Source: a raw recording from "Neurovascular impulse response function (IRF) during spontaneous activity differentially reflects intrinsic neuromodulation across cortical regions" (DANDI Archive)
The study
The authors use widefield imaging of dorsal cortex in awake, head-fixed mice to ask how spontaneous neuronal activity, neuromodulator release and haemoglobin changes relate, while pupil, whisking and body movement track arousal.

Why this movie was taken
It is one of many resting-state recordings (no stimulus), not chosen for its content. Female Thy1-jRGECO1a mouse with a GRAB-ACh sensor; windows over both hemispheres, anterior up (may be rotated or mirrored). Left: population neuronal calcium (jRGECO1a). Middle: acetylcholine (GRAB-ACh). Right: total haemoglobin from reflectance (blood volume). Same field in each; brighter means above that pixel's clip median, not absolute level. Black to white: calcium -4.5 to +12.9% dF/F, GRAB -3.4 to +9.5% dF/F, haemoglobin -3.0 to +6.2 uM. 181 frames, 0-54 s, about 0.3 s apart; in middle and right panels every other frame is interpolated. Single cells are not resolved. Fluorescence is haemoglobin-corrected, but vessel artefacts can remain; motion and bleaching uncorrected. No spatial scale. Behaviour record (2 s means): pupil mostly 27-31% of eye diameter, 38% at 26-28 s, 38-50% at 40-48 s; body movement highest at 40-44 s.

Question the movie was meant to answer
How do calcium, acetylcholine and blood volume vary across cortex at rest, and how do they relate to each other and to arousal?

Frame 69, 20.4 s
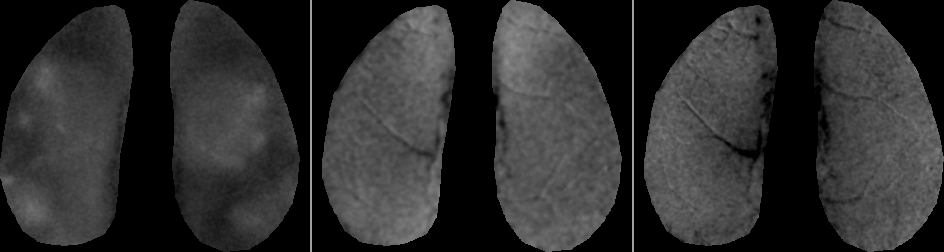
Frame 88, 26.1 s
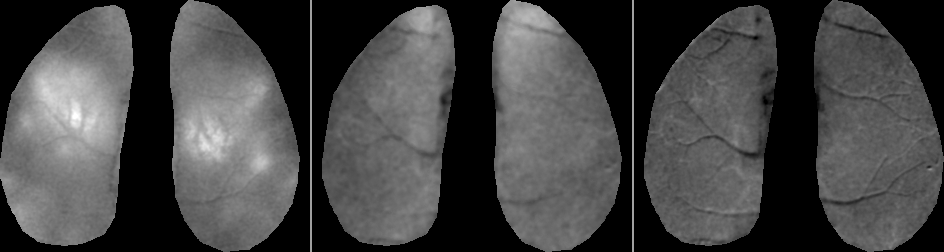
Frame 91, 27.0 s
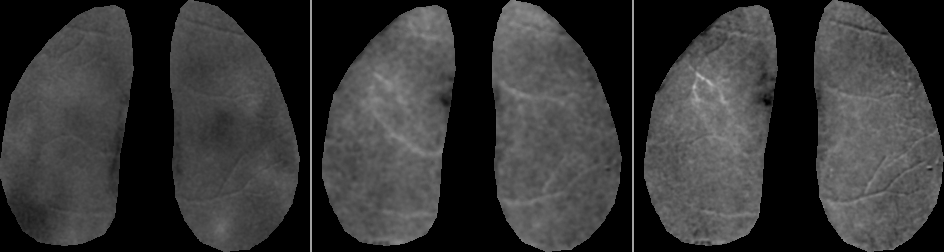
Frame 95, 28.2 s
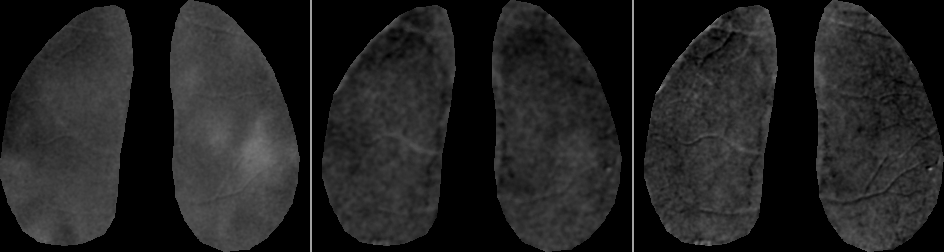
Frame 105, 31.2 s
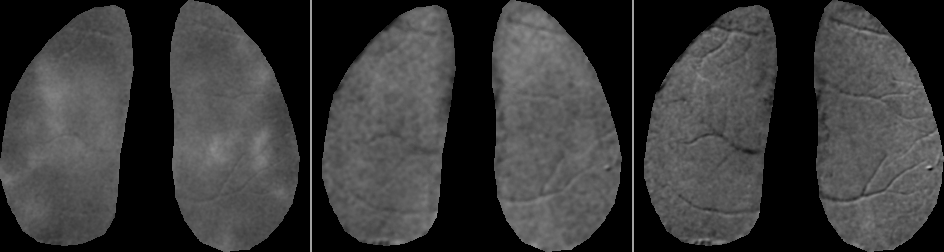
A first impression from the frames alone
Draining veins may brighten in the acetylcholine channel after central bursts even when blood volume shows little: a possible hidden venous oxygenation signal. Seen: midline-draining vessels are bright in the acetylcholine panel at 18.3 s, about 1.2 s after the 17.1 s central burst, while haemoglobin is nearly featureless. They are bright again at 27.0-27.6 s after the 26.1 s burst, still clear at 27.6 s when only the branching arterial tree stands out in haemoglobin. At 44.7-45.3 s the left vein stands out in acetylcholine as the arterial pattern there fades, and at 50.7 s it stands out after the 49.8 s peak. Known: functional hyperaemia raises venous oxygenation, and incomplete correction leaves absorption changes in fluorescence. Inference: the vessel residual may report venous oxygenation after bursts too weak to change local blood volume. Against this, the veins are also bright at 1.5 s without a known preceding burst, and dark at 7.5 s with flat haemoglobin, so motion or channel timing remains a rival.

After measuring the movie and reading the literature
Veins brighten in corrected sensor images after bursts
In short recordings from two mice, surface veins tended to look brighter in the acetylcholine-sensor images about one second after bursts of cortical activity (21 of 38 bursts), most likely because the correction for changing venous blood is imperfect; whether oxygen is involved could not be tested.

What could not be tested comes first. The files hold no separate oxy- or deoxyhaemoglobin, no uncorrected fluorescence and no mutant-sensor control, so a venous oxygen signal cannot be shown or excluded.

Large surface veins carry blood to the midline. The first reader saw them brighten in the acetylcholine panel after central calcium bursts, at times without a blood-volume change. Several cited frames are interpolated. Real samples confirm brightening at 18.0-18.6 and 27.6 s with HbT near zero in the left central vein, but at 45.6 and 50.4 s HbT rises too. A one-signed vein map leads the GRAB panel, apart from motion doublets.

Vein brightness follows burst-region calcium by 1.2 s (r about 0.5). Three of three other acetylcholine movies peak at 0.6-1.2 s; the norepinephrine movie does not. Counted by event, 21 of 38 bursts in four movies and two mice are followed by a clear vein signal, against base rates of 0.29-0.33; one movie (4/11) is near base rate. In the main movie four of five veins show the lag; the right frontal vein does not.

The reader missed an opposite phase: veins darken in GRAB and HbT together at several times, some at burst onset. The two usually share sign (4 of 4 acetylcholine movies), as if correction were too strong over veins; the norepinephrine movie has the opposite sign. Early HbT loss in large veins at locomotion onset is published (PMC11931294), and movement may drive part of this.

Is something hidden from HbT? There are hints. Vein residuals of the green and red channels still agree after HbT, flank tissue and motion are removed, clearly in 4 of 5 movies. Absorption would do this; so might defocus, pulsation aliased by 0.6 s sampling, or crosstalk. Against oxygenation, the residual's burst timing exceeds placebo masks in only 1 of 5 movies, the red-channel vein signal has no significant burst lag in the second mouse, and there the GRAB residual looks like noise from sample to sample. Textbook physiology does expect veins to gain oxygen with little HbT change (PMC5003860).

I conclude: residual haemoglobin absorption, about 75%; an oxygenation part, about 35% and untested. The dataset record does not mention it; the paper was not found in PMC. The practical message is a caution: vessel pixels in corrected sensor maps can carry burst-timed non-neuronal signal.

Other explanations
1. Movement- or respiration-linked venous pressure change, bursts coincident (about 50%, overlaps with (a)). Body movement v next 2 s bin of vein GRAB: r 0.73 main (includes the large bout), 0.31, 0.15, -0.14: for it in 1-2 of 4. Movement record too coarse to separate.
2. Lateral motion, channel timing, defocus or pulsation aliased at 0.6 s (about 15% as main cause). Doublets exist. Main movie proxies: GRAB r -0.11, 0.17, HbT -0.46, 0.56; motion terms leave the cross-channel residual. In the NE movie motion matters (r 0.61). Defocus and aliasing untested.
3. Acetylcholine or sensor in vessel walls (under 5%): signal shared with the red channel and with a norepinephrine movie; no mutant control.
4. Contrast with brightening flanking tissue (about 10%): predicts darkening at zero lag, not a peak at 1.2 s; may explain dips. Regressing flank GRAB leaves the peak in the main movie but weakens it elsewhere.
5. Chosen frames: rejected for the lag, accepted for the claim that HbT shows little each time.
6. Green-red crosstalk raising the cross-channel agreement (about 10%, contributor); reported as 3-9% for this type of rig (PMC11177117).
7. Drainage from the burst site: central and posterior veins lag alike (0.58 v 0.53 after HbT regression), against it; right frontal vein does not lag (0.31, p 0.08 after regression), leaving some regional difference.

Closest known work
Nearest: PMC5003860 (opened): veins in hyperaemia show strong HbR decrease with little dilation and minimal HbT change, and fluorescence correction rests on approximate pathlengths. Same physiology and artefact source. Left as new: only that a vein residual in corrected GRAB-ACh maps follows spontaneous bursts by about 1 s (4 movies, 2 mice).
PMC11931294 (opened): early HbT decrease in large draining veins at locomotion onset, then recovery. Matches the dips; locomotion and reflectance only.
PMC6893036 (opened): locomotion raises cortical oxygenation even where blood volume hardly changes. Not burst-triggered veins.
PMC11177117 (opened): correction method.
PMC12119086 (opened): activity-independent GFP signals from haemodynamic occlusion.

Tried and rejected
First peak detection returned no events because of a coding slip; corrected in a check. Circular-shift p values are coarse (75 shifts); placebo masks and random event times were added, and the residual timing weakened in the other movies. 2 s movement means could not separate movement from bursts. Array movie excluded. NE movie detrended because slow drift gave flat correlations at all lags. Vein masks came from the GRAB panel of the same clip, which favours large vein signals (not a particular lag). Each clip is 54 s of a 600 s run, median-subtracted and smoothed, with alternate samples interpolated: this can invent the even frames and hide sub-0.6 s timing, and short clips leave 5-13 events each; it would not by itself create a one-signed vein map or a delay in odd samples. The authors' correction could have produced the vein signal, and that is the favoured reading.

